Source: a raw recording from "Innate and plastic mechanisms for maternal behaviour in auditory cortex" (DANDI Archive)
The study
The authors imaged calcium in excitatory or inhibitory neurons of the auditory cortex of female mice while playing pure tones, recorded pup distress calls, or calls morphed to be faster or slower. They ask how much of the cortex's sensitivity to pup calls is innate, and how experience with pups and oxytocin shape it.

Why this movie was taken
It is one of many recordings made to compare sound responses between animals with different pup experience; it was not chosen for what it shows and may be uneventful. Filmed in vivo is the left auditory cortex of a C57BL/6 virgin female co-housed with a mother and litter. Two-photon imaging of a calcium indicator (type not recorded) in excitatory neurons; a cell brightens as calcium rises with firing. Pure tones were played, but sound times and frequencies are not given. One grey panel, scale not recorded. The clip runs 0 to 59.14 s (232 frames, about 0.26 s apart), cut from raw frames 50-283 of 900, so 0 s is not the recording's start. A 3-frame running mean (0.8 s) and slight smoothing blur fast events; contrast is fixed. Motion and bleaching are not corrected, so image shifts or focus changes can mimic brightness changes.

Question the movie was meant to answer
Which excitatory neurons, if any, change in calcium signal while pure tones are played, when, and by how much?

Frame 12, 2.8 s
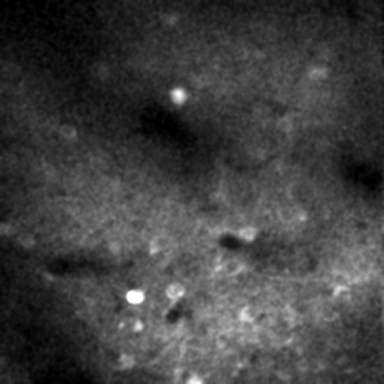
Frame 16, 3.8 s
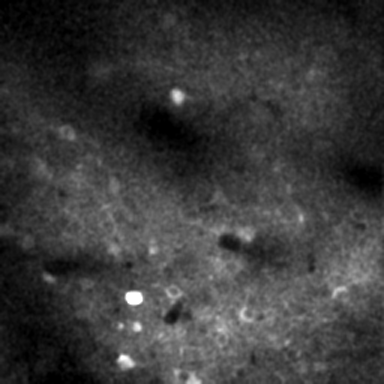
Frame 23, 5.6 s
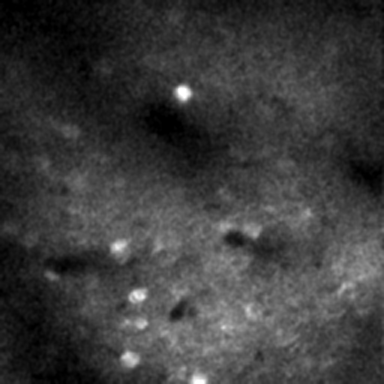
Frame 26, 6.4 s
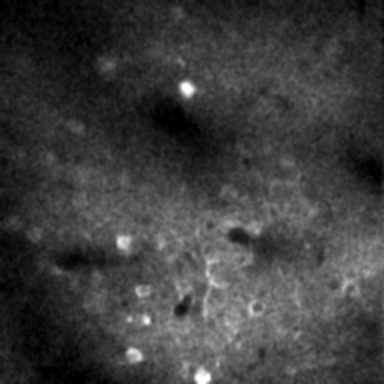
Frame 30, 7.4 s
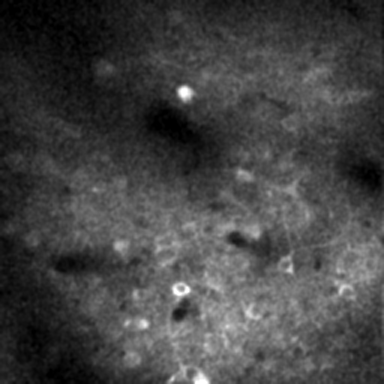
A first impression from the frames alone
A dim, distant upper-right soma lights with every burster event, including the weak one. Seen: the same small upper-right patch brightens at about 2.8, 7.4-8.4, 23.6, 28.7, 43.8, 48.9 and 53.8-54.0 s. These are the burster's six strong bursts and its weak rise near 23.3 s. The patch is absent or much fainter in panels from 13-22, 30-42 and 55-59 s. The notes mention it in passing but never link it to the burster. Inference: it follows the burster more reliably than the pyramidal cell or the ring above the dark gap, which do not join visibly at 23 and 48.9 s. Joint activity over that distance fits a common input, plausibly tones, better than local coupling. The weak 23.6 s burst may then be a real sub-maximal response.

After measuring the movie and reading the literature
Two distant hearing-cortex sites brighten together on a beat
A faint spot in one corner of the imaged field brightened in all seven moments when a bright, far-off cell did, on a regular 5.12-second beat that probably marks the tones being played, so the two probably just respond to overlapping sets of sounds.

What cannot be tested comes first: tone times and frequencies are not stored, so no measurement here shows that sound caused these events. 

The observation holds. The faint upper-right patch brightened in 7 of 7 events of the repeat burster and had no other detected event in 59 s. One of the seven patch events is below the peak threshold and was caught by its onset; the burster's own weak event was likewise read from the trace. No circular shift approaches the observed correlation (0.73 against 0.38). The pattern survives three background rings and omission of motion correction. Three of seven events do fall while the image is displaced by 4-5 px, but still larger displacements leave the patch unchanged. Running-mean smoothing could blur which site leads, not make distant places light together. Whether the patch is a soma is unsettled: it is flattened and two-lobed.

The interpretation, common input from tones, is likely but only partly supported. In its favour, the patch's seven onsets keep a 20-frame, 5.12 s beat (vector strength 0.99, scan-corrected p 0.0003), and the 900-frame recording is exactly 45 such blocks. Patch and burster answer the same 7 of 11 beats, while two other cells fire on beats 4 and 7, where the patch is silent. A sequence of different tones would do this.

Against it, the beat is not established independently of the patch. My first test on 36 other sites ignored that cells fire together. Collapsed to 14 population events it is p 0.022 at 20 frames but 0.44 after scanning periods, and the seven population events that the patch does not share show no beat (p 0.49). Of 40 onsets in the 12 other named cells, 31 are near the beat, many of them in shared events; two cells have none. No such beat appeared in four other movies. In the same mouse under morphed calls both sites are silent, which fits sound selectivity but also a small change of depth.

The weak 23 s burster event is on the beat, and the patch and, weakly, the pyramidal cell rise with it, contrary to the first reader. This is compatible with a submaximal response, not proof of one. The pair is not special: two other cells match the patch as well (r 0.75-0.76), and amplitudes in shared events do not rise together (r -0.35).

The source paper could not be read. The nearest opened work, PMC7331716, shows mixed tuning and positively biased signal correlations across similar fields, and PMC12685297 shows co-tuned cells widely spread. What remains new is one example, and a hint that the missing stimulus timing might be recovered from the full recording.

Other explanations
1) Spontaneous or state-driven population synchrony: about 15%. For: several cells join, the whole-frame mean rises with most events, and population events not shared with the patch show no beat. Against: the patch's tight 20-frame phase and the silent beats on which other cells fire. 2) Motion, focus or neuropil artefact: about 3%. For: 3 of 7 events (frames 31, 191, 211) fall while the image is displaced by 4-5 px, so my earlier statement that the image was still was wrong; true focus changes were not measured. Against: 4 of 7 occur within 1.8 px of rest; displacements of 8.3 and 6.9 px at frames 25 and 200 give patch values of only 0.01 and 0.03; r with shift -0.01 and -0.10. 3) Special coupling of these two sites: about 2%. Against: other cells match the patch equally (ring at 288,125 r 0.75; cell at 70,132 r 0.76), and amplitudes across the 7 shared beats do not covary positively (r -0.35; burster saturates). Independent of cause: the patch may be a dendrite or two processes rather than a soma, about 30%.

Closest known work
Nearest opened: PMC7331716, two-photon tone responses in mouse A1 including C57BL/6. Same: frequency preferences mixed across fields about 370 um wide; pairwise signal correlations used to infer shared input (L2/3 mean 0.17 in C57BL/6, bias positive). Differs: known tones, many neurons, no pup experience. PMC12685297 (opened): co-tuned neurons spatially intermingled and spread across a 550 um field; differs by holographic stimulation. PMC8387235 (opened): same group of questions on maternal behaviour, tones used only to locate auditory cortex. PMC3949116 (opened): connectivity, not informative here. PMC5614559 and PMC7269667: abstracts only, local heterogeneity of tuning. Left as new: only that this one recording contains such a pair and a probable hidden 20-frame schedule; no new principle.

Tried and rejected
Motion and glow as origin: shift correlation, large-displacement controls, three rings, uncorrected frames. Chance alignment: circular shift. Periods other than 20: only 10, its harmonic, and neighbours of 20 do well for the patch. Independent beat in other sites: not established once synchrony is collapsed, replacing the too-lenient tests of checks. Amplitude covariation within shared beats: absent, weakened by saturation. 20-frame beat in four other movies: none, and no other period passed the null there either, so those nulls had no positive case outside the main movie. Processing of the raw data: the 3-frame mean widens events and blurs order by about a frame but cannot create co-activation of separate places 20 frames apart; the 59 s excerpt limits the count to 7 events; fixed contrast clips the burster but not the patch (max 159).

